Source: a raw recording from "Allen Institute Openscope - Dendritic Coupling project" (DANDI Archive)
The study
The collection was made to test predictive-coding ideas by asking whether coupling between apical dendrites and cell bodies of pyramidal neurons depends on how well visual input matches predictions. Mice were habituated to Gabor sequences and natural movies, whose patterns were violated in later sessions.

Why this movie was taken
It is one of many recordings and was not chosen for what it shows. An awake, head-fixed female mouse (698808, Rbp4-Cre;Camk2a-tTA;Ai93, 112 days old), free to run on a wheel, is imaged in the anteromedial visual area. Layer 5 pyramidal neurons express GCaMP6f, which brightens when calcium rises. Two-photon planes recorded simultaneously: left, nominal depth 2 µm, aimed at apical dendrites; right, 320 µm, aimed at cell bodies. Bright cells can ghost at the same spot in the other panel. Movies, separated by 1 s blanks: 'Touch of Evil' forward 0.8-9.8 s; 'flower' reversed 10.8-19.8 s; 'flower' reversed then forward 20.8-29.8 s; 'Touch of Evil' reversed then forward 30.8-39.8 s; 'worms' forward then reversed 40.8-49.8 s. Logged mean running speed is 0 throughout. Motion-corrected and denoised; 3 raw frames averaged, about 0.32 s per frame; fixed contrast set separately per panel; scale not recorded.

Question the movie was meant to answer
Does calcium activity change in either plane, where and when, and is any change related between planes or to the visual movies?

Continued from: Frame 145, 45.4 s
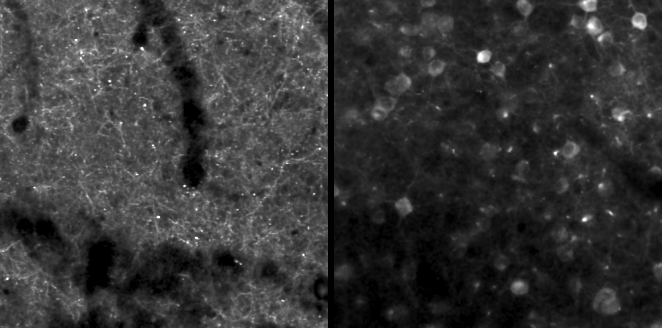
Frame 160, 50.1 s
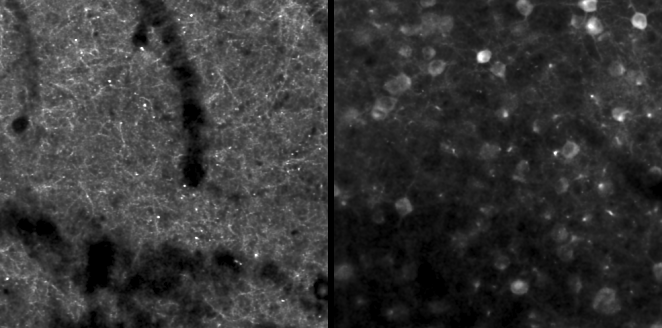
The neuron probably represented by the spot beside the ring-shaped soma has two more strong calcium events, with matching activity near the surface. At 46.0 s the spot and the branched process light, the lateral branch more weakly, and the vessel-end segment hardly at all, so spread within the tuft was incomplete this time. At 49.2–49.5 s all of them rise together, the spot as high as anywhere in the movie; it is still raised at 50.1 s, after the branches have faded. This recurrence strengthens their link, although shared input is not excluded.

Other cells fire between these events. An irregular, hazy deep cell flares at 46.0 s. At 46.6 s the lower-edge structure of 30.9 s lights with part of the same superficial segment beside the large vessel, so that pairing repeats. At 47.3 s several superficial segments at the lateral edge light together, probably one tuft, as a small elongated deep structure brightens, on one coincidence. The bright-centred structure flares at 47.9–48.2 s with no sign of the 9.8 s tuft, further weakening that match. A blurred soma appears at 50.1 s, in the blank.

The 46.0 s event follows any halfway reversal of "worms" by about 0.7 s, but similar events occurred mid-clip and in a blank, so reversal cannot be singled out as the cause.

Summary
Layer 5 pyramidal neurons receive input on basal dendrites near the soma and on apical tufts near the surface; back-propagating spikes and dendritic calcium spikes are known to link the two. Here GCaMP6f showed sparse activity passing from cell to cell in a still mouse, in clips and blanks alike. Overall activity varied widely: busiest from 9.8 to 12.6 s, across a blank, and nearly silent in both planes from 34.7 to 39.7 s. Somata fired brief bursts, such as the edge soma at 10.7 s and two neurons at 12.3 s, and most signals cleared within one to two seconds. Near the surface, groups of branches lit abruptly at 9.8, 17.6, 43.5 and 44.8 s, probably tuft-wide calcium events; the 17.6 and 43.5 s events were the same arbor. A deep spot beside a ring-shaped soma, probably an apical trunk, repeatedly brightened with a set of superficial branches (1.9–10.1, 13.9, 16.7, 33.7, 40.3, 44.8, 46.0 and 49.5 s).

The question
Yes for calcium and for links between planes; no clear link to the visual movies. Calcium changes in scattered cells and branches in both planes. The deep spot tracks the lateral branch, a branched process and a vessel-end segment throughout, with no measurable lag (r 0.86–0.93; time-shifted traces reach at most about 0.35 for the lateral branch). This is close to the r of at least 0.92 reported among tuft branches of single layer 5 cells (PMC6974354), so one neuron is likely, though no continuous dendrite is visible. Three other pairs repeat: a compact deep structure with a forked process above it (2.2 and 25.8 s), the soma beside the polygonal one with a short process (9.1–10.1 and 16.7 s), and a lower-edge structure with a segment by the large vessel (30.9 and 46.6 s). Other pairings rest on one event or failed on a second. No population-wide response followed any clip onset, offset or possible reversal. Reversed "flower" opened two clips, yet activity in their first 4.5 s was no more alike than at mismatched times. Smaller visual responses and any effect of prediction remain unresolved.

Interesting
The spot's neuron recruited its visible tuft branches nearly every time, but at 46.0 s the vessel-end segment stayed dark. Spread into the tuft may therefore vary with spike pattern or inhibition. Confidence is moderate that it is one cell, low for the failure; tracing it and imaging faster would test both. By contrast, the branch that lit alone at 23.6 s probably only crosses the lateral branch, as the two never share an event.

A five-second lull in both planes spanned any reversal of "Touch of Evil" and ended about 0.2 s after the clip, when trunk and tuft fired together. A drop in arousal is possible, and so is an offset response. The lull is sure, its cause unknown; pupil tracking and many offsets would separate these.

A column of superficial puncta brightened about 0.5–1.2 s after both "flower" onsets and the "worms" onset, but not after either "Touch of Evil" onset, and it was also active before the first clip and mid-clip at 17.0 s. It could be a visually driven axon or a dendrite cut in cross-section. The recurrence is sure, the onset link weak; repeated, shuffled clip onsets and reconstruction would test it.

